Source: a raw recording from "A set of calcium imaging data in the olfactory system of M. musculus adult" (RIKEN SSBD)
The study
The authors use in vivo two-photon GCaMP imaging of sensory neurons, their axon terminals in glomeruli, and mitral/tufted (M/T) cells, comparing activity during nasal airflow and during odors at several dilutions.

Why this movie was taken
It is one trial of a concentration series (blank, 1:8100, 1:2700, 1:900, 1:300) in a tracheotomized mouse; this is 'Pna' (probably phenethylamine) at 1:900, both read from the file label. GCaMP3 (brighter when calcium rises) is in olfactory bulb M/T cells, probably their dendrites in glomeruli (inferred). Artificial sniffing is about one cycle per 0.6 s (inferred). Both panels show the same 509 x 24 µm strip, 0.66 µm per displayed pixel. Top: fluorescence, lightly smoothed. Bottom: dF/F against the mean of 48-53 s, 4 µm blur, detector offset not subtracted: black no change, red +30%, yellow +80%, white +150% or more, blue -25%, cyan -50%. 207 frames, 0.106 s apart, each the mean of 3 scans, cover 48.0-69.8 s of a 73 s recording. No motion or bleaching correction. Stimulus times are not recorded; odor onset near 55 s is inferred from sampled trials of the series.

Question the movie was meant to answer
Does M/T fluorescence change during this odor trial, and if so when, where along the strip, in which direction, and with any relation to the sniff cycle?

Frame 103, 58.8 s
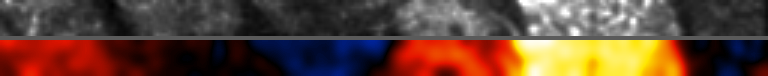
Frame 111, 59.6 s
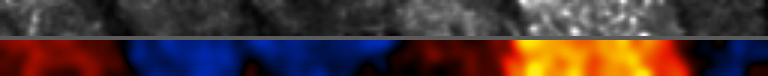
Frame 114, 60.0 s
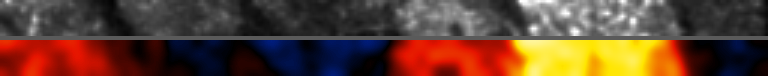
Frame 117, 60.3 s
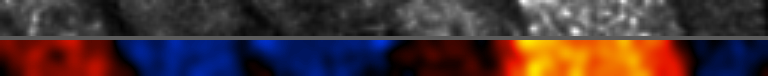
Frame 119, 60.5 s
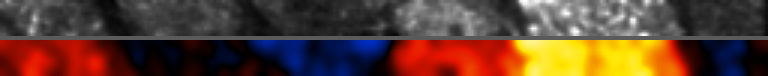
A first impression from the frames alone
The sustained odor signal halves while the sniff pulse on top stays nearly constant. Seen: crest and following trough go from about +126/+94% to +99/+66%, +91/+59%, +86/+55%, +83/+52%, +75/+47% and +74/+41%. The pulse stays near 28-33% while its floor falls by more than half. A simple loss of gain would shrink both. Inference: adaptation may act mainly by subtraction, or tonic and sniff-locked calcium may have different sources, such as lingering odor or slow dendritic currents versus phasic receptor input. Established: a saturating indicator compresses pulses at high calcium, so the true pulse could shrink as the floor falls and still look constant.

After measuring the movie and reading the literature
Steady odor signal fades; sniff pulses mostly persist
In one smell-processing unit of one mouse, the steady part of the odor signal fell by a third to more than a half over about five seconds in 4 of 4 odor trials while the pulse on each sniff changed by less than about 10%, but a partly saturated calcium indicator could explain this as well as real brain adaptation.

The test that would decide the meaning of this finding, an absolute calibration of the indicator, cannot be run on these movies, and the nearest substitute came out level. A model of simple gain loss seen through a saturating indicator fits the sniff pulses as well as a constant pulse does (leave-one-out error 0.0244 against 0.0246). What follows is therefore a secure observation with an open cause.

When a tracheotomized mouse receives an odor in regular artificial sniffs, calcium in the mitral/tufted dendrites of one strongly responding glomerulus shows a raised floor and, on it, a pulse per sniff. In the 1:900 trial the floor falls to 0.50 of its starting value (CI 0.42-0.57) and the pulse to 0.86 (0.74-1.04); the gray panel, free of the colormap, gives 0.50 and 0.88. Clipping, motion and background are too small to produce this. It repeats in 4 of 4 odor trials: from 1:8100 to 1:300 the floor ends at 0.66, 0.60, 0.53 and 0.40 of its start, and the pulse at 0.94, 1.02, 0.93 and 1.01. With one trial per dose and unknown order, the dose ranking is only suggestive. All of this concerns one glomerulus of one mouse. Of the other five, only glomerulus 4 gives a weak same-sign case, and much of its pulse is already there before odor.

The pulse is not strictly constant: in 1:300 it dips and recovers, and in 1:8100 it declines slightly late.

A slow but linear indicator is excluded, because removing its smear deepens the floor's fall. Saturation is not. GCaMP3 binds calcium steeply, first peaks are nearly equal across a 27-fold dilution, and simulated gain loss at 70% occupancy reproduces the weakest-odor trial. On inversion the dissociation survives if peak occupancy is below about half, narrows near 65%, and disappears above about 80%. Speaking for a real dissociation, the pulse in 1:300 does not shrink while the mean falls from 1.40 to 1.06, and the dim glomerulus 4 behaves alike. I give a real dissociation 45-50%, saturation about 40%, and residual odor most of the rest, since the blank also responds in the odor window.

Adaptation over inhalations that grows with concentration, and tonic beside inhalation-linked signals, are known; the nearest paper opened is PMC8059884. What is left as new is the separate measurement of a spared pulse. The probable source paper (Iwata et al. 2017) could not be read and may plot these traces.

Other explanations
1. Saturation (indicator, or receptor/dendrite) compressing early pulses on top of simple gain loss: about 40%.
FOR:
- First crests nearly equal over a 27-fold dilution (2.5-2.7 top dF/F).
- Gain loss plus a Hill-type ceiling, with trial-specific pulse depth, fits as well as a constant pulse per trial: rms 0.020 v 0.021, leave-one-out 0.0244 v 0.0246. The free fit drifts to a floor parameter that is not physical, but a fixed ceiling of dF/F 5-6 (peak occupancy about 0.6) still gives 0.021-0.022. Plain proportional scaling without a ceiling is rejected (0.100).
- A shared curve fits about as well as a line (0.0503 v 0.0525).
- Pure gain loss simulated at occupancy 0.7, n 2.9 gives floor 0.67, pulse 0.99, close to 1:8100.
- At inverted occupancy about 0.65 the gap narrows (n 2.1: 1:900 0.52/0.71), and above about 0.82 it vanishes or reverses.
- Published GCaMP3 Hill coefficient 3.2, Kd 330 nM.
AGAINST: the late 1:300 pulses and glomerulus 4; blocks with larger dF/F0 do not clearly keep more pulse (r -0.18 to 0.25), although 1:900 terciles rise in the order saturation predicts (0.76, 0.83, 0.91). Trials having different pulses at the same brightness excludes only a single shared curve.

2. Residual or accumulating odor with constant per-sniff delivery: about 10%. No odor trace; the blank responds in the odor window.

3. Slow indicator or overlapping tails under one falling gain: under 5%; floor should then lag the pulse (inference, with).

4. Bleaching, drift, motion or display scaling: under 3%.

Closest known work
Nearest, opened (passages): PMC8059884, Moran et al. 2021. Glutamate and calcium imaging on M/T dendrites under repeated inhalation; inhalation-driven transients, tonic components, and adaptation that strengthens with concentration. Same: glomerular M/T signals, repeated inhalation, dose-dependent adaptation. Differs: one T2-T1 index for response amplitude. What is left as new is only the separate floor and pulse measurement with the pulse spared, in one glomerulus.

PMC8578712 (opened, passages): tonic and inhalation-linked parts of M/T drive can be affected differently by iGluR block, which also reduces adaptation. Pharmacology; no constant-pulse claim seen.

PMC5719977 (opened, passages): Thy1-GCaMP3 mitral cells adapt to a continuous odor, strong responses most. Somata, 40 s, no sniff-level split in the passages read.

PMC3610170 (opened, passages): models M/T GCaMP2 signal from sniff-triggered responses whose amplitude decays with sniff number, i.e. the single-gain alternative.

PMC4672005 (opened, passages): M/T spiking changes similarly with adaptation and with lower concentration.

PMC6597857 (opened, passages): prolonged excitation outlasting a sniff may shape tonic excitability.

PMC4630588 (opened, passages): GCaMP3 Hill 3.2, Kd 330 nM, dissociation half-time 131 ms.

PMC7378796 (opened, passages): sniff-locking of M/T calcium and the Iwata citation.

PMC4585128 (not opened; abstract only): habituation after 30 s of odor reflects reduced receptor-neuron input.

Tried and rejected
- Colormap or display clipping as the cause: rejected; the gray panel gives the same ratios.
- Motion: first attempt failed on a library argument; rerun in a check, negligible.
- Background pulse: gap pulse under 8% of the glomerulus pulse.
- Linear low-pass smear: rejected by deconvolution. The decay constant was fitted at odor offset and may include odor clearing.
- Two spatially separate populations: not supported; block floor and pulse correlate 0.65-0.84.
- My earlier argument that differing trial curves speak against saturation: weakened, since trial-specific pulse depth restores the fit; probabilities lowered.
- Exact indicator linearization: impossible without detector offset and resting calcium; scanned over a range instead (its printout was cut at the end).
- Generalizing to other glomeruli: not possible. Glomeruli 2, 3 and 6 have little positive odor response.

